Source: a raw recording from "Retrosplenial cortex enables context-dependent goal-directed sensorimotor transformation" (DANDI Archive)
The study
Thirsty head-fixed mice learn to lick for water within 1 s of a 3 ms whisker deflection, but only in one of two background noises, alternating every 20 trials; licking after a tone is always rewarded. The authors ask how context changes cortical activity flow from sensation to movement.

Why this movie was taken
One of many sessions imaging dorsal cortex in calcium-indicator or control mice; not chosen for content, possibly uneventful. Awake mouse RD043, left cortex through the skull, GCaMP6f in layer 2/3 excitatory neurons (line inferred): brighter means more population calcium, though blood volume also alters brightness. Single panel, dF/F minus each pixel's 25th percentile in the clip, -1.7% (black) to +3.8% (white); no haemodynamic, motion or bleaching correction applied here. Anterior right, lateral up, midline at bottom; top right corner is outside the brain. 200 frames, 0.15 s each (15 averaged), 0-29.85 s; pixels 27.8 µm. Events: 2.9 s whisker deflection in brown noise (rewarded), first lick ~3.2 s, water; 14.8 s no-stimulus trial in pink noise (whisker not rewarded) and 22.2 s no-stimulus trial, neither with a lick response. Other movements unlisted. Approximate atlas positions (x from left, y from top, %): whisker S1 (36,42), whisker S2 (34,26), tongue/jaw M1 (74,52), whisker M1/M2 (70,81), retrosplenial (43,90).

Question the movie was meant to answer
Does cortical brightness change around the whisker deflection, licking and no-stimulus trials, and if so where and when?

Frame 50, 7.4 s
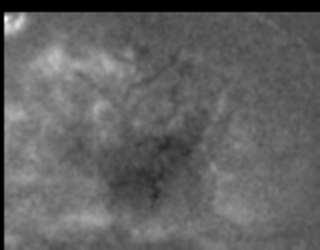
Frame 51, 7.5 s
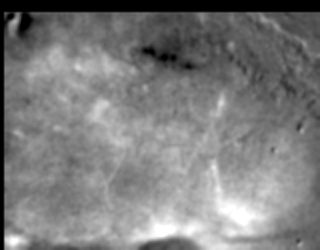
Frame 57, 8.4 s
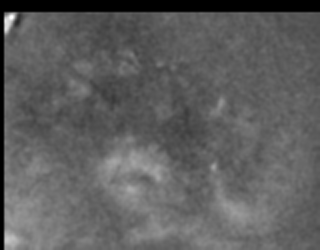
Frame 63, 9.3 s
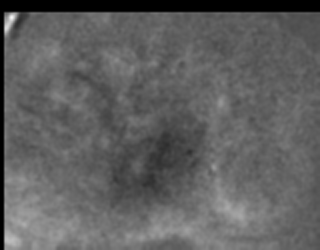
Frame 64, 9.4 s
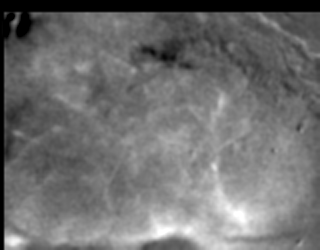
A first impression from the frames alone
The clip probably spans a context switch, and some 'spontaneous' activity may be a response to the noise change. The 2.9 s trial is in brown noise and the 14.8 s trial in pink noise, so the background sound must have changed between them (inference from the background). The frames show unexplained activity in this gap. Cortex posterior to whisker S2, near presumed auditory cortex, brightens abruptly at 6.6-6.9 s. Movement-like limb bursts follow at 7.5 and 9.4 s, and after about 10.5 s the movements become rarer and the activity more local. A noise change could drive auditory cortex, startle or reorient the mouse, and start a new behavioural state. That would bear directly on the study's question and would mean these bursts are not stimulus-free. The switch time is unknown, and satiation after water could also explain the quieter second half.

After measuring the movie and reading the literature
Cortical flash near an untimed background-noise switch
The background noise must have changed somewhere in a 12-second gap, and a patch of cortex near the hearing area lit up during that gap, but the same patch also lights up when the noise is constant, so this clip cannot show that the sound change caused it.

The decisive tests could not be run: no switch time is available, 0 of 5 other movies contains a known switch, and there is no body video or haemodynamic correction. The mouse was rewarded for a whisker touch in brown noise at 2.9 s; its next trial, at 14.8 s, was in pink noise. A switch between them is deduced from the labels.

The described events are real. After licking, much of the cortex darkens and then recovers. During recovery a compact spot about 19% across and 25% down, posterior to the approximate auditory point, rises from -0.18 to 1.53% dF/F between 6.45 and 6.75 s. The skull edge is still, no frames are duplicated and the surround rises less. I infer a mainly neural core on a slower vascular recovery. At 7.5 and 9.45 s, limb and frontal cortex brighten together with frame motion. After 10.5 s movement epochs are brief and somewhat rarer.

The causal reading gains no support. Of 12 local rises of this spot in this mouse's two clips, 7 fall where labels rule out a switch, including one of equal size at 18.6 s; the gap holds a second rise at 13.05 s. The largest, at 22.95 s in the other clip, follows its last labelled trial, so a late switch there is not strictly excluded. That clip also has a movement burst at 14.85 s between brown trials and no detected motion from 5.85 to 14.85 s after water. Flash, burst and quieting therefore do not need a switch. Flashes are not followed by motion above chance (4 of 10). An auditory-region rise at 4.5 s recurs in the same-mouse clip and the GFP mouse, so it is not specific.

Against my reading: 6.75 s is the largest raw step at this site in the two clips of this mouse, it occurs in stillness, and its full spatial pattern has no close match. GFP can brighten here too, so calcium is inferred. I give a switch at 6.6 s about 15%. Startle fits poorly, since it can begin within 50 ms of a sound, although sounds can evoke slower movements and twitches.

Averaging limits timing to 0.15 s; display clipping hides limb signal until about 6.9 s but not the patch.

The source paper already reports the average proposed: auditory-cortex activation within 100 ms of transitions, with slightly stronger retrosplenial activation towards the unrewarded context, and a caption (Figure 3-figure supplement 5A) describing the images. The figure was not available. A delayed movement sequence after the switch would be new, but one untimed event is no evidence for it.

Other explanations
Switch at about 6.6 s drove the flash, about 15%. For: the paper reports auditory activation within 100 ms of transitions; a switch is in the gap; the mouse was still. Against: no timestamp; 7 of 12 comparable rises are switch-free; no local rise where another mouse's tone response peaks (26.9,22.4%), although mice differ.
Switch at another time: possible. The auditory ROI minus global has its largest rise at 4.5 s (+0.80), but the same-mouse clip with no switch then rises +0.68 and the GFP mouse +0.90 (4.35 s), so it is not specific.
Startle by noise caused the bursts, about 5%: delays would be 0.75-2.7 s, while startle-like movements to sound can begin in under 50 ms. Slower orienting is not excluded.
Motion or vascular artefact: contributes to the bursts (edge and vessel relief) and to the dip and recovery; less likely for the 6.75 s core. Against my calcium inference: GFP rises at this ROI reach +2.98% raw and +0.69% local, around licking. The motion threshold found no events in the GFP clip although its median motion is high (0.155), so its 'still' label in a check is not valid.
State change from the switch, versus reward consumption or the imposed 2-5 s no-lick window: the latter is favoured for the quieter second half.

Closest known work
PMC13313688 (source, opened) is nearest: same dataset, same kind of switch, trial-averaged auditory and RSC activation within 100 ms. Differs: here one untimed, more posterior event with later bursts. What would be left as new is only a delayed movement sequence after a switch, which is not shown here.
PMC13326863 (opened): sounds elicit whisking and whole-body twitches nearly identical to spontaneous ones. Differs: tones, auditory-cortex neurons, no context switch.
PMC9905016 (opened): sound-evoked visual-cortex activity is predicted by small body movements. Differs: electrophysiology, no noise-context switch.
PMC6555798 (abstract only, not opened): human auditory cortex adapts to abruptly changing background noise.
PMC12119086 (opening only, not opened): haemodynamic contamination measured with GFP.

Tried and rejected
Duplicate frames: none in any clip. Edge motion at 6.6-6.9 s: none; the index reads only frame movement, so small whisker or face movements are unseen. Matching the whole 6.75 s difference map: no match above 0.55; best lateral match 0.72 (12.3 s) in the main clip and 0.77 (12.6 s) in the same-mouse clip. So the local patch recurs but the whole pattern does not, which counts against calling the event fully ordinary. Tone trials in other mice: peaks (26.9,22.4) and (28.1,14.4)%; the third tone trial gave no clear auditory peak. Dating the switch from brightness: rejected as circular. 
Display and processing: floor clipping affects 9-10% of in-frame pixels at 6.0-6.15 s, falling to 1.7% at 6.75 s; the limb ROI is fully clipped at 6.0-6.45 s, so its early recovery is hidden, but not after 6.9 s; the patch is not clipped. Averaging 15 frames limits timing to 0.15 s, so a 100 ms response cannot be ordered. The per-pixel 25th percentile shifts levels, not step timing. Smoothing is 0.8 px. The excerpt is one clip with no other switch, so it can hide a switch response or suggest a false one.

